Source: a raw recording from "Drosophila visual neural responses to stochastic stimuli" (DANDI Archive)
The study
The authors alter single cell types in the fly motion-detection circuit, mainly through ion channel expression, to ask how input timing sets the speed tuning of motion detection. T4 (light edges) and T5 (dark edges) are direction-selective; T4 receives excitation from Mi1 and Tm3 and inhibition from Mi4 and the amacrine cell CT1.

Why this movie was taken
It is one of many raw recordings collected to compare T4/T5 responses across manipulations and genetic controls; it was not chosen for what it shows and may be uneventful. A living female fly with CT1 output blocked by tetanus toxin (T4T5_GC6f_CT1_TNT) is imaged in the optic lobe by two-photon microscopy (930 nm). T4 and T5 express GCaMP6f, brighter as calcium rises. Left: fluorescence, fixed contrast. Right: dF/F against each pixel's 25th percentile in the clip, -45.5% (black) to +849.5% (white), dim pixels damped. 195 frames, 0-59.69 s, each averaging 4 raw frames (taken as 13 Hz; the header's 3 Hz is thought an error); the first 780 of 12762 raw frames. The session used visual stimuli, but their type and timing here are not stored. Scale not recorded. Frames appear already motion-corrected; black margins and jumps can remain, and 17 raw frames were moved back. Stripes or uniform flicker are probably stray stimulus light. No bleaching correction. Orientation is uncertain.

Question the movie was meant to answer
With CT1 output blocked, does T4/T5 calcium change during the session, and where and when?

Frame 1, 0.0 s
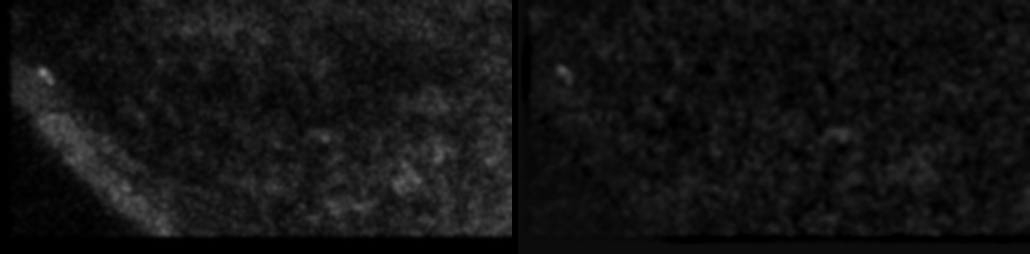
T4 and T5 neurons are the fly's first strongly direction-selective cells, T4 for moving light edges and T5 for dark ones. T4 dendrites lie in the innermost medulla layer and T5 dendrites in the first lobula layer; both send axons to four lobula plate layers, one per preferred direction. From other work, each T4 dendrite compares excitation from Mi1 and Tm3 with offset inhibition from Mi4 and CT1, and CT1 also contacts T5. CT1 is a single wide-field amacrine cell whose terminals act almost independently in each column. Here tetanus toxin cleaves its synaptobrevin, blocking vesicle release, so the test is how T4/T5 respond without that inhibition, which might leave responses larger, broader or less selective.

GCaMP6f picks out two territories: a smooth band along one edge of the tissue, probably a dendritic layer or a lobula plate layer, and a broader, patchy neuropil beside it. I cannot assign either firmly with the orientation unknown.

The population is close to rest. dF/F is low nearly everywhere, so the band's brightness reflects dense processes and indicator rather than activity. Only a tiny spot at one end of the band and a faint arc in the patchy neuropil sit slightly higher, perhaps weak local calcium in a few neurites, though noise could explain the arc.

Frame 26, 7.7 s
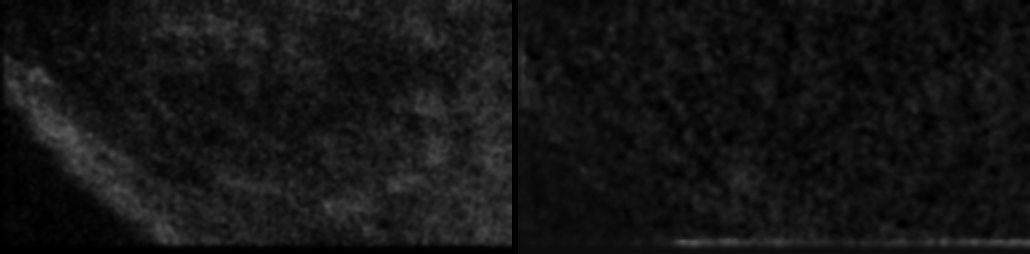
T4 and T5 neurons give a brief burst of activity in the clip's first second, then rest. By 0.3 s a compact clump of neurites in the patchy neuropil, well away from the smooth band, reaches about three times its resting fluorescence at its brightest, and neighbouring neurites, the far end of the band and scattered processes rise weakly with it. The clump's neighbours peak at 0.6 s, and all of this is gone by about 1.5 s, in step with the clump's raw fluorescence, so it is real calcium entry. Several flies in this dataset, including controls with intact CT1, also brighten in their first seconds, so the start of scanning or of the display may be the trigger.

From about 2 s to 7.7 s no dF/F rise stands out from the noise. The spot at one end of the band fades over two seconds and returns weakly at 6.5 s, when the brain sits displaced, so tissue movement may be carrying a bright process into focus. The bright line along the margin at 7.7 s is a registration edge, not calcium.

Losing CT1 output has thus not produced runaway activity, which would fit T4/T5 needing visual drive to depolarise, but without a control this quiet says little about CT1's role.

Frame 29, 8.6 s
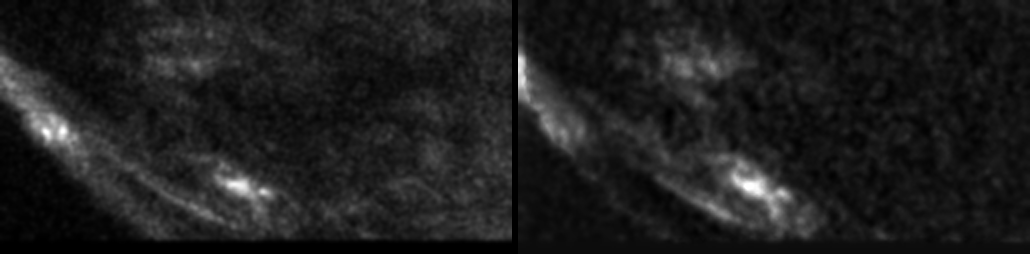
T4 and T5 neurites become active together at several separate sites, the first strong calcium response of the clip. dF/F rises weakly by 8.3 s in a patch deep in the neuropil and a strip beside the smooth band. By 8.6 s it is several-fold in a compact clump, with a thin strand between clump and band and one segment of the band also lit. The rest of the neuropil stays quiet, including the clump that was active in the first second.

This spread over a few hundred milliseconds fits GCaMP6f reporting shared visual drive to a limited group of columns, probably from a stimulus covering part of the eye's view. The separate sites may be dendrites and axon terminals serving the same region, or different direction layers. The brain shifts slightly, so movement into focus may add to the thin strand, but hardly explains the whole pattern.

T4/T5 can therefore still be driven without CT1 output; whether the response is abnormally large needs controls.

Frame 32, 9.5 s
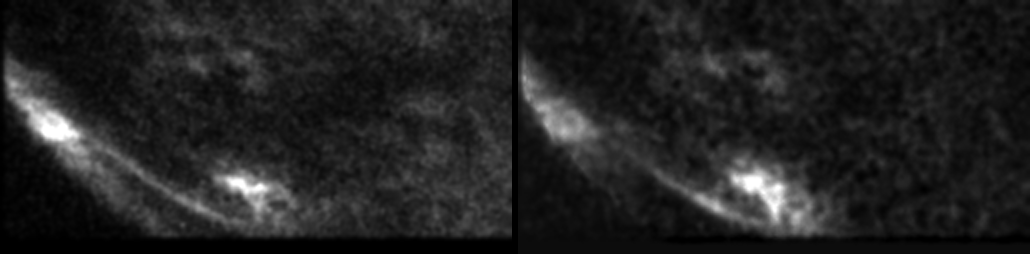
T4 and T5 neurites stay active for another second, but the sites no longer follow one time course. The compact clump keeps its several-fold dF/F, and its side branch brightens by 9.2 s into a forked, connected shape that is still strong at 9.5 s. The thin strand beside the band stays lit, and the band's brightest segment gains fluorescence. Meanwhile the patch deep in the neuropil fades to scattered specks, and most other tissue remains quiet.

GCaMP6f usually decays within several hundred milliseconds, so the clump probably has continuing calcium entry, from ongoing or repeated visual drive. The fading patch may belong to columns the stimulus has left, or to cells with another preferred direction. The brain shifts slightly by 8.9 s, so focus change may contribute to both the fork and the fading.

Weaker CT1 inhibition could prolong such a response, but so could a long stimulus; these frames cannot separate them.

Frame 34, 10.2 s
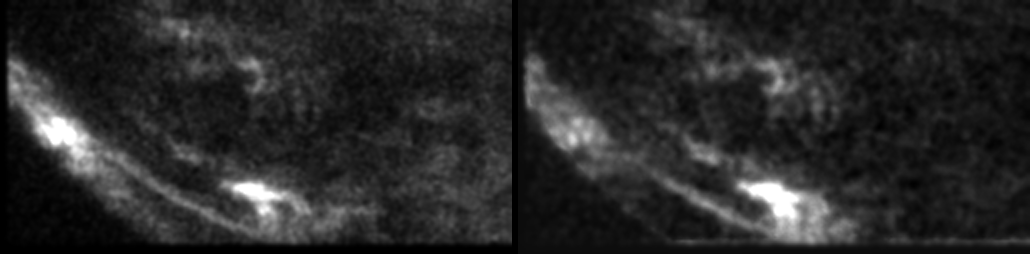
T4 and T5 activity strengthens and recruits more sites. The clump's dF/F climbs by 9.8 s until its two branches merge into one body near the top of the display range, and it holds there at 10.2 s with a weaker halo beside it. A new short segment lights up at 10.2 s in line with the clump and roughly parallel to the thin strand, so it may belong to neighbouring columns of the same layer. The thin strand meanwhile loses about a quarter of its dF/F, and the smooth band gains only modestly.

In the deep neuropil a curved arc brightens by 9.8 s on the side of the fading patch away from the band, and the patch itself partly recovers at 10.2 s as further neurites join. The arc's position supports my suggestion that the stimulus was moving on to other columns, while the patch's recovery suggests that drive to neighbouring columns overlaps.

The brain shifts again, which could bring some fine processes into focus, but the clump's sustained growth probably reflects continued calcium entry. How much missing CT1 inhibition adds remains unknown.

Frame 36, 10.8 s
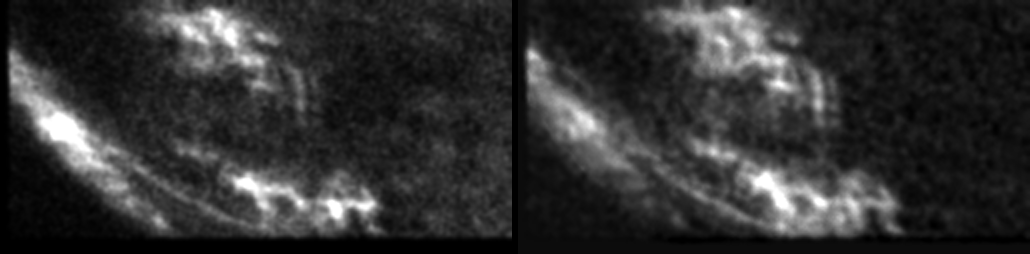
T4 and T5 activity now spreads to a much larger population, with the active sites shifting rather than all brightening together. Beside the clump, neurites farther along the same layer rise faintly by 10.5 s and form a strong branching cluster by 10.8 s, while the clump's own dF/F eases from its peak. The smooth band joins in: its brightest segment climbs at 10.5 s, then softens as fluorescence extends along the band.

In the deep neuropil, the arc intensifies at 10.5 s beside a new thin strip, then activity fills a broad patch by 10.8 s. Columns here are retinotopic, so this successive recruitment would fit an edge sweeping across the eye's view, though a widening stimulus or different response delays could look similar. The changing shapes in the deep patch may partly reflect focus shifts, but simultaneous gains in three territories argue for real calcium entry.

Much of the tissue beyond these sites stays quiet, so activity remains spatially restricted even with CT1 output blocked.

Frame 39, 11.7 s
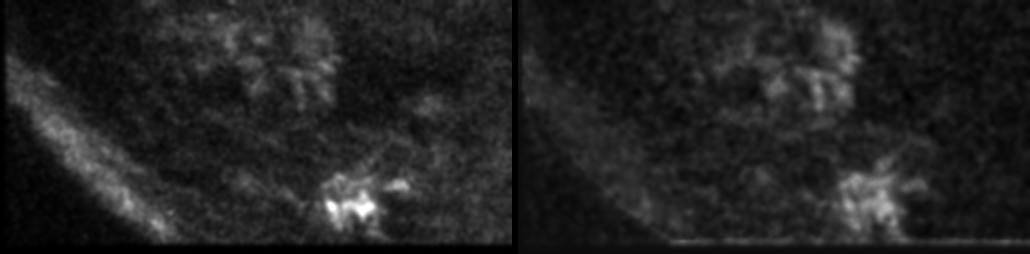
T4 and T5 calcium now falls across most of the active region, and the remaining activity moves farther from the bright segment of the smooth band. The original clump loses a third of its dF/F by 11.1 s and more than four fifths by 11.7 s. The branching cluster farther along the layer peaks at 11.1 s and stays active, with a small spot rising beyond it at 11.7 s. The deep patch likewise dims sharply by 11.4 s, while neurites along its far side peak later. The band follows the same course: its bright segment sinks, whereas the stretch farther along peaks at 11.1 s and is still raised at 11.7 s. The thin strand is nearly lost.

The matching displacement in three territories strengthens the case for drive sweeping across retinotopic columns, although the brain shifts at 11.4 and 11.7 s and may alter which fine processes are in focus.

The clump's fall, halving in about half a second, suggests that its earlier persistence reflected continuing input rather than slow calcium clearance. Blocking CT1 output therefore does not prevent prompt recovery here.

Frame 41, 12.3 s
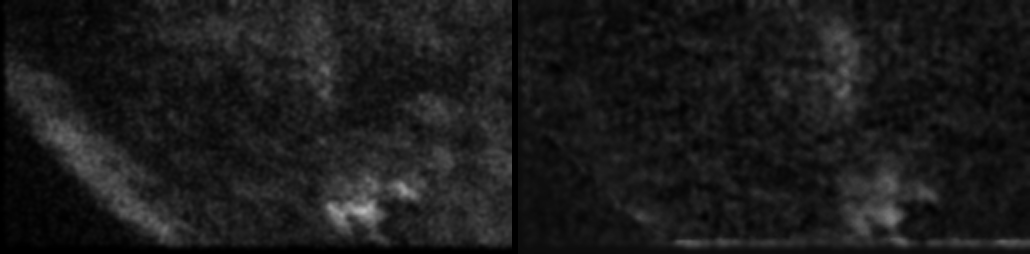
T4 and T5 are returning toward resting calcium, with the last activity confined to the columns recruited latest. In the deep patch, the neurites nearer the smooth band go quiet by 12.0 s, and the strip left along the far side fades further by 12.3 s. The branching cluster falls more gradually: its dF/F drops at 12.0 s and is a weak, diffuse glow at 12.3 s. The far stretch of the band also still holds some raised fluorescence at 12.0 s, though the thin rim along its outer edge probably includes displacement, and some blurring of the cluster may be focus change.

The small spot beyond the cluster is the last site to peak: its fluorescence nearly doubles over rest at 11.7 s and has barely fallen by 12.3 s, so it is probably a late-recruited neurite rather than just a brightly labelled process. No strong new sites appear farther along, so the drive has probably ended or moved beyond the imaged columns, leaving GCaMP6f to decay.

Without CT1 output, the late-recruited sites also begin to recover within about a second, though normal decay here is unknown.

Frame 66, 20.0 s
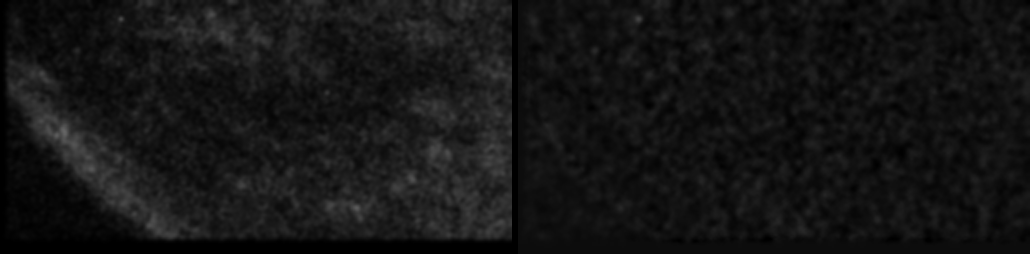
T4 and T5 return to resting calcium and stay there, so the response was a bounded episode rather than the start of sustained activity. By 13.5 s the late-recruited branching cluster keeps only about an eighth of its peak dF/F and the strip in the deep neuropil has sunk into the noise. From about 16 s to 20.0 s no site rises above the background flicker. The cluster's fluorescence fades in step to a faint patch, and the small spot beyond it dims too. The smooth band keeps its resting glow, so the loss of signal is not a general loss of focus.

The background beyond the tissue, which brightened as the response ran, stays about half again above its earlier level from 13 to 20 s. It does not follow the calcium, so it is probably stray stimulus light, meaning the display was still bright while the cells were silent. That fits T4/T5 responding to change rather than steady brightness: the drive ends when edges stop moving, not because the stimulus goes dark.

Without CT1 output, T4/T5 show neither lingering calcium nor rebound here.

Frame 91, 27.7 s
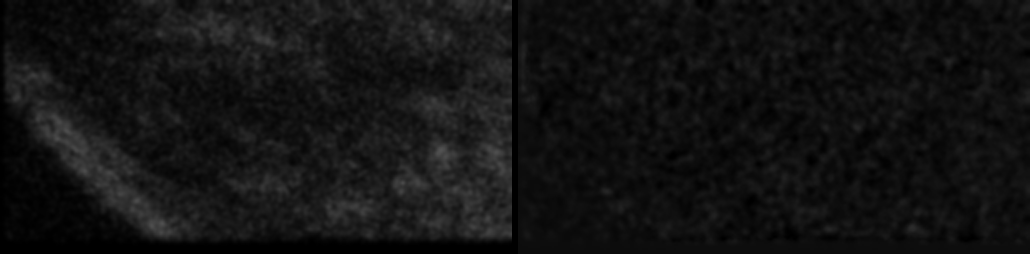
T4 and T5 stay near resting calcium for about four and a half more seconds, then respond briefly at a few sites. The late-recruited cluster of the first response flickers up weakly at 24.9 s. By 25.5 s a short, forked group of neurites well away from the smooth band rises clearly in fluorescence and dF/F, peaking at 25.8 s at less than half the earlier clump's peak, when a second small clump still farther from the band joins it. Both are fading at 26.5 s, as the far end of the band brightens. All sites are back at baseline by 27.7 s. The line along the tissue's cut margin is a registration edge.

The sites rise in turn over about two seconds, which fits visual drive moving across a few columns. A focus change alone would not easily produce this local forked shape, since similar shifts at 21.2 and 24.0 s lit no such neurites. The stray background light falls steadily from about 20 to 26 s, so the response comes as the display finishes darkening. That would suit T5, which signals dark edges, but the indicator is in both cell types.

The circuit remains responsive without CT1 output, and this weaker response also ends within about two seconds.

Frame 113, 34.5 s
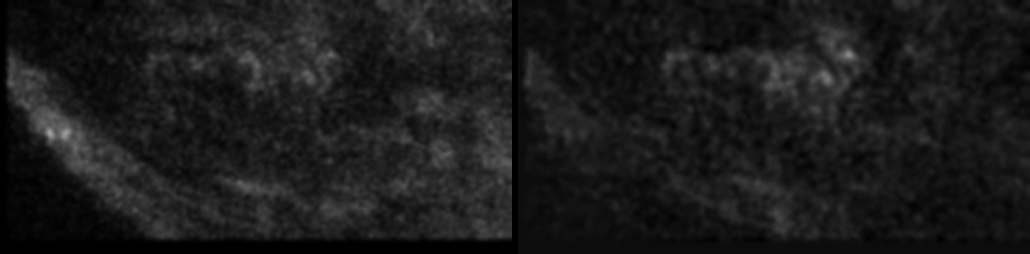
T4 and T5 neurites enter a second extended response after staying near rest until about 32.3 s. From 32.6 s a looped group of neurites in the deep neuropil, on the side nearer the smooth band, rises in dF/F, with a weak trail toward the strands beside the band by 33.2 s. It holds until 34.2 s, when a separate group appears at the far side of the neuropil, away from the band. By 34.5 s that far group is the stronger, reaching several-fold dF/F at a few points, and the first loop survives only in part. The strands have brightened, and the band shows a modest, diffuse rise around two bright spots.

The early loop matches the weak deep patch that opened the first response. The far group then lights before the columns between, unlike the first response, where recruitment ran outward through them. The brain barely moves here, so focus explains little of this.

The background light beyond the tissue is rising again, as during the first response, so a second visual sweep is likely. Without a control the effect of the missing inhibition cannot be measured.

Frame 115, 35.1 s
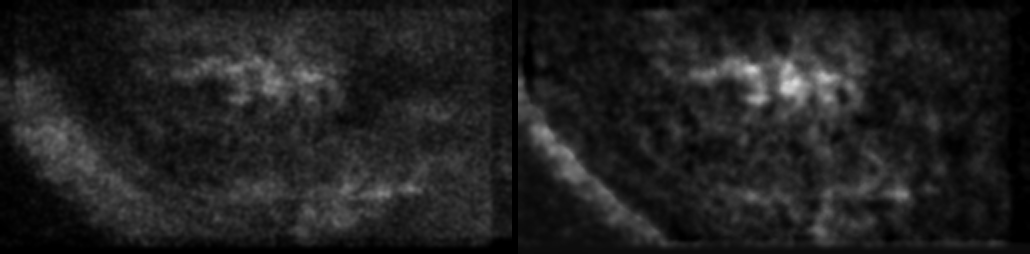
T4 and T5 calcium climbs steeply in the deep neuropil, so this second response is still building, and its front is now moving toward the smooth band. At 34.8 s the far group reaches several-fold dF/F together with a hooked neurite midway along the chain. By 35.1 s the strongest activity lies at mid-chain, and neurites still nearer the band have joined to form a nearly continuous row of bright clumps. The first response spread the other way, so a stimulus crossing the same retinotopic columns in the opposite direction is a good fit.

The layer beside the band agrees: a spot far along it lights at 34.8 s and lengthens into a line by 35.1 s, when the site of the first response's clump is only beginning to rise. The thin strand keeps gaining slowly.

The brain moves sharply at 35.1 s, so the bright rim on the band's outer edge is displacement, and the clumps' new shapes may be partly motion blur. The displacement is too small to account for the shift of activity along the chain, which is probably real, visually driven calcium entry.

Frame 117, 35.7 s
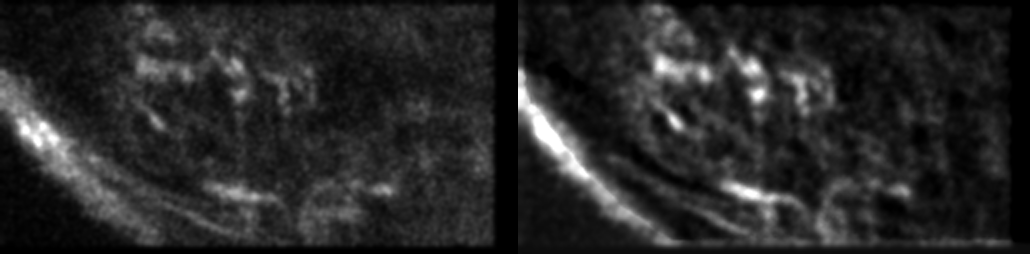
T4 and T5 neurites stay strongly active, and the activity keeps moving toward the smooth band even though the brain is moving. The band's near-saturated outer rim, paired with a dark strip on its inner side, mainly marks tissue sliding outward. Even so, one segment of the band gains raw fluorescence and resolves into bright spots by 35.7 s, so some calcium entry there is plausible.

In the deep neuropil, the row of clumps extends bandward at 35.4 s. By 35.7 s it separates into several clusters, the brightest now including the end nearest the band, with a short neurite newly lit on that side, while the far group fades. In the layer beside the band, the segment at the first response's clump site lights at 35.4 s and strengthens, while the line farther along shrinks to a spot. Both territories therefore show recruitment toward the band, the reverse of the first response, which fits a stimulus sweeping the same columns in the opposite direction.

The sharpening of fine strands at 35.7 s may reveal a new focal plane, but the inward shift spans several times the tissue's displacement. Without CT1 output, activity still remains patchy.

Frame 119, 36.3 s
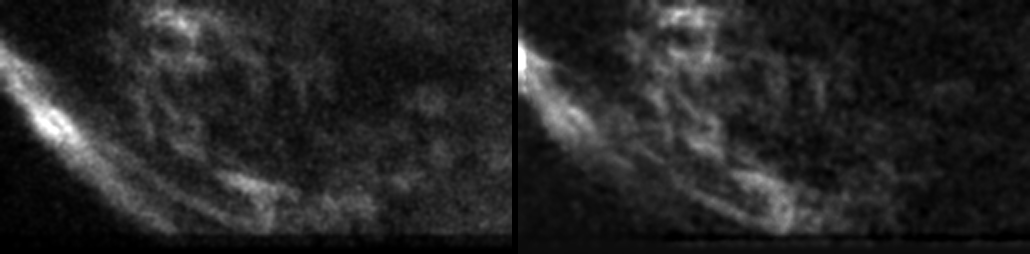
T4 and T5 calcium passes its peak at most sites and begins to fall, while a few neurites are still being recruited. In the deep neuropil, the clusters farthest from the smooth band soften by 36.0 s and are only faint traces at 36.3 s, whereas a ring-shaped group at the neuropil's margin gains fluorescence and dF/F. In the layer beside the band, the lit segment stays strong at 36.0 s, then weakens into a hooked outline continuous with a thin strand, and the spot farther along fades.

The band's intense rim vanishes by 36.0 s as the brain moves back, confirming that it was displacement. One segment nevertheless keeps high fluorescence with a moderate, diffuse dF/F rise, which strengthens the case for calcium entry there.

Drive is probably ending or shifting between columns, leaving GCaMP6f to decay. Focus is still changing, so these frames cannot show how fast T4/T5 recover without CT1 output.

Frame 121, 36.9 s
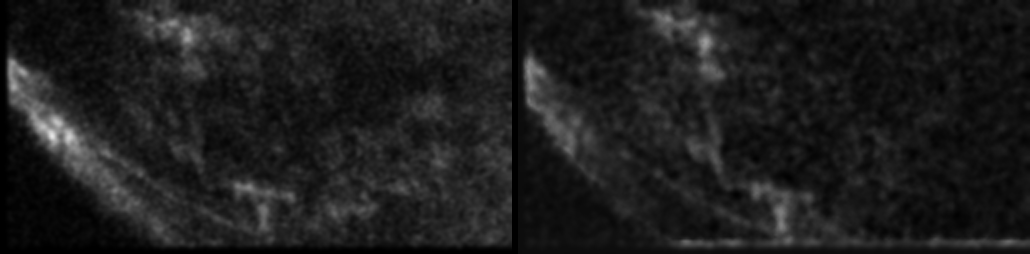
T4 and T5 calcium continues to fall across most of the responding region, leaving two main groups of active neurites. In the deep neuropil, the ring-shaped group is still strong at 36.6 s, though partly carried past the edge of the field, and by 36.9 s it has dimmed to a short row of spots. The lit segment beside the smooth band thins to a forked, T-shaped outline that keeps a moderate dF/F. The fine strand next to it sharpens at 36.6 s, then loses most of its dF/F.

The smooth band's fluorescence and dF/F both drop by 36.9 s, which fits GCaMP6f decaying after drive ends, though the brain shifts again here and part of the drop may be displacement. A thin process now leading from the deep neuropil toward the forked segment probably came into focus, since its surroundings are dimming.

As in the first response, activity without CT1 output subsides unevenly, perhaps reflecting when each column was last driven.

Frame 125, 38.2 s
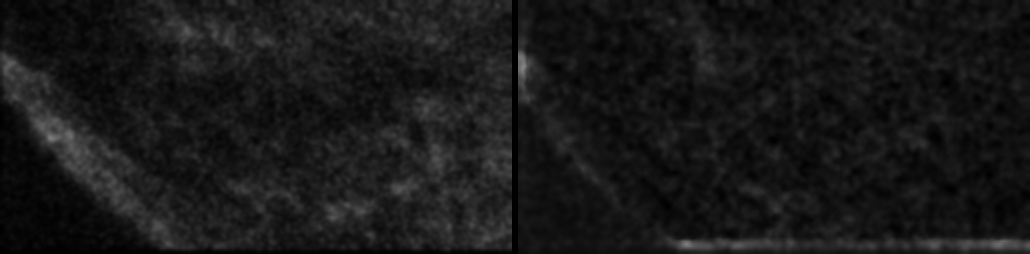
T4 and T5 return to resting calcium, ending the second extended response about five and a half seconds after it was first seen. The forked group beside the smooth band loses most of its dF/F by 37.2 s, leaving a diffuse glow that is almost gone by 38.2 s. The row of spots in the deep neuropil falls more slowly, with a small remnant at 37.8 s and only a trace at 38.2 s. The band's bright spots sink into its even resting glow, which supports real calcium entry there earlier.

The abrupt blurring of the fork and fine strands at 37.2 s probably includes a focus shift. However, the resting clumps elsewhere in the patchy neuropil keep their brightness, so the overall fall is mostly GCaMP6f decaying after drive ended. The faint outer rim on the band at 38.2 s is displacement.

Twice now, T4/T5 recover from an extended response without CT1 output, so this release is not needed to end a response, though normal recovery speed is unknown here.

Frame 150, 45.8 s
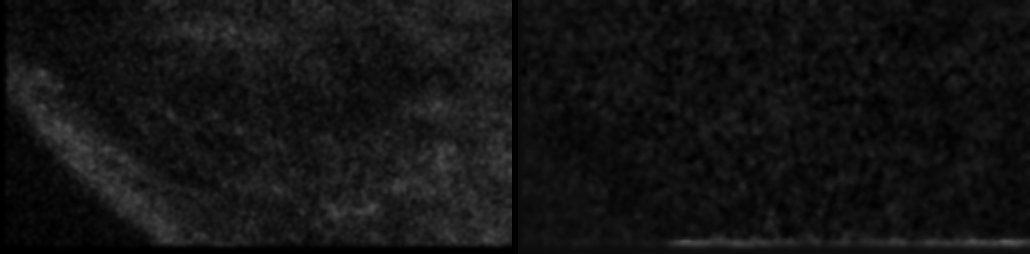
T4 and T5 stay at resting calcium for these seven and a half seconds, a second long quiet after a strong response. The last traces of dF/F in the neuropil are gone by 39.4 s, and no neurite rises above the noise afterwards. The resting clumps in the patchy neuropil mostly persist in place, so the silence is not simply a loss of the imaged layer.

The bright rim along the smooth band at 44.6 s is not a response: it pairs with a dark strip on the inner side, the band's raw fluorescence does not rise, and all of it vanishes by 45.8 s as the brain moves back. The band ends slightly dimmer than at 38.2 s, perhaps from a focus change or some bleaching.

As after the first response, the stray light beyond the tissue stays raised, until about 44 s. The display was therefore probably bright and steady, and T4/T5 without CT1 output again stay silent under unchanging light, as motion detectors lacking a moving edge should.

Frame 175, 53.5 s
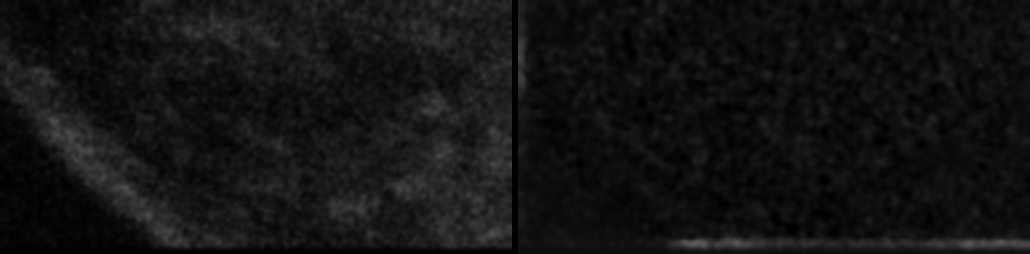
T4 and T5 break their second long quiet with a response that moves through several small sites for over three seconds, then return to rest. Weak patches rise at 47.7 and 48.3 s. By 49.2 s two spots light at exactly the forked group active near 25.5 s, and by 49.8 s a clump beyond them, farther from the smooth band, is strongest. The response peaks at 50.5 s, when a chain of separate clumps is lit, including the one that was active in the clip's first second, which doubles its raw fluorescence. At 50.8 s the far end of the band and the late-recruited cluster of the first response brighten as the chain fades. Weak streaks remain at 51.1 s and everything is quiet by 52.3 s.

The band's bright segment stays at rest. The brain hardly shifts, so these gains are real calcium entry. The same columns answering again, with the band's end last, favours a repeated visual stimulus over spontaneous activity. The stray background light is falling through 45-51 s, as in the event near 25.5 s, so a dark edge crossing columns away from the strong sites would fit, perhaps driving T5.

Without CT1 output this weaker response also stays local and ends cleanly.

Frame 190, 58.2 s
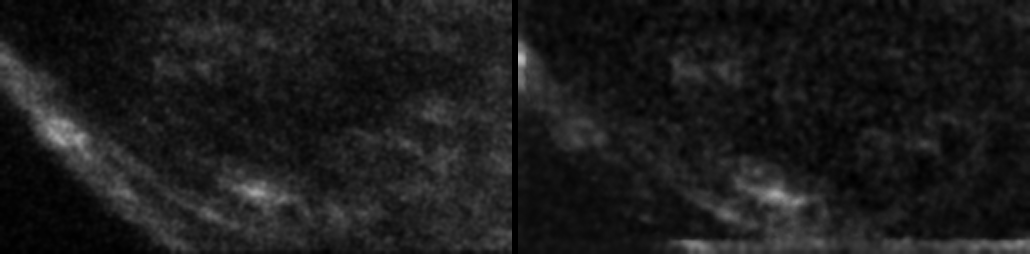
T4 and T5 stay at resting calcium until about 56.6 s, then enter a third strong response. By 57.2 s a weak patch of dF/F appears in the deep neuropil, with faint strands beside the smooth band. By 58.2 s a branching clump shows a several-fold rise, the strand between it and the band is lit, and one band segment gains raw fluorescence with a moderate dF/F rise. The deep patch persists weakly, so the layer beside the band now dominates.

This arrangement of clump, strand and band segment closely resembles the first response, suggesting that the same columns are driven again. The strong responses also begin near 8, 33 and 57 s, about 25 s apart, which favours a repeating visual stimulus over spontaneous activity, although three onsets are few.

The brain shifts at 57.2 s, explaining the thin rim on the band and perhaps sharper strands, but hardly the clump's rise. Without CT1 output, T4/T5 remain repeatedly drivable, with activity still confined to particular sites.

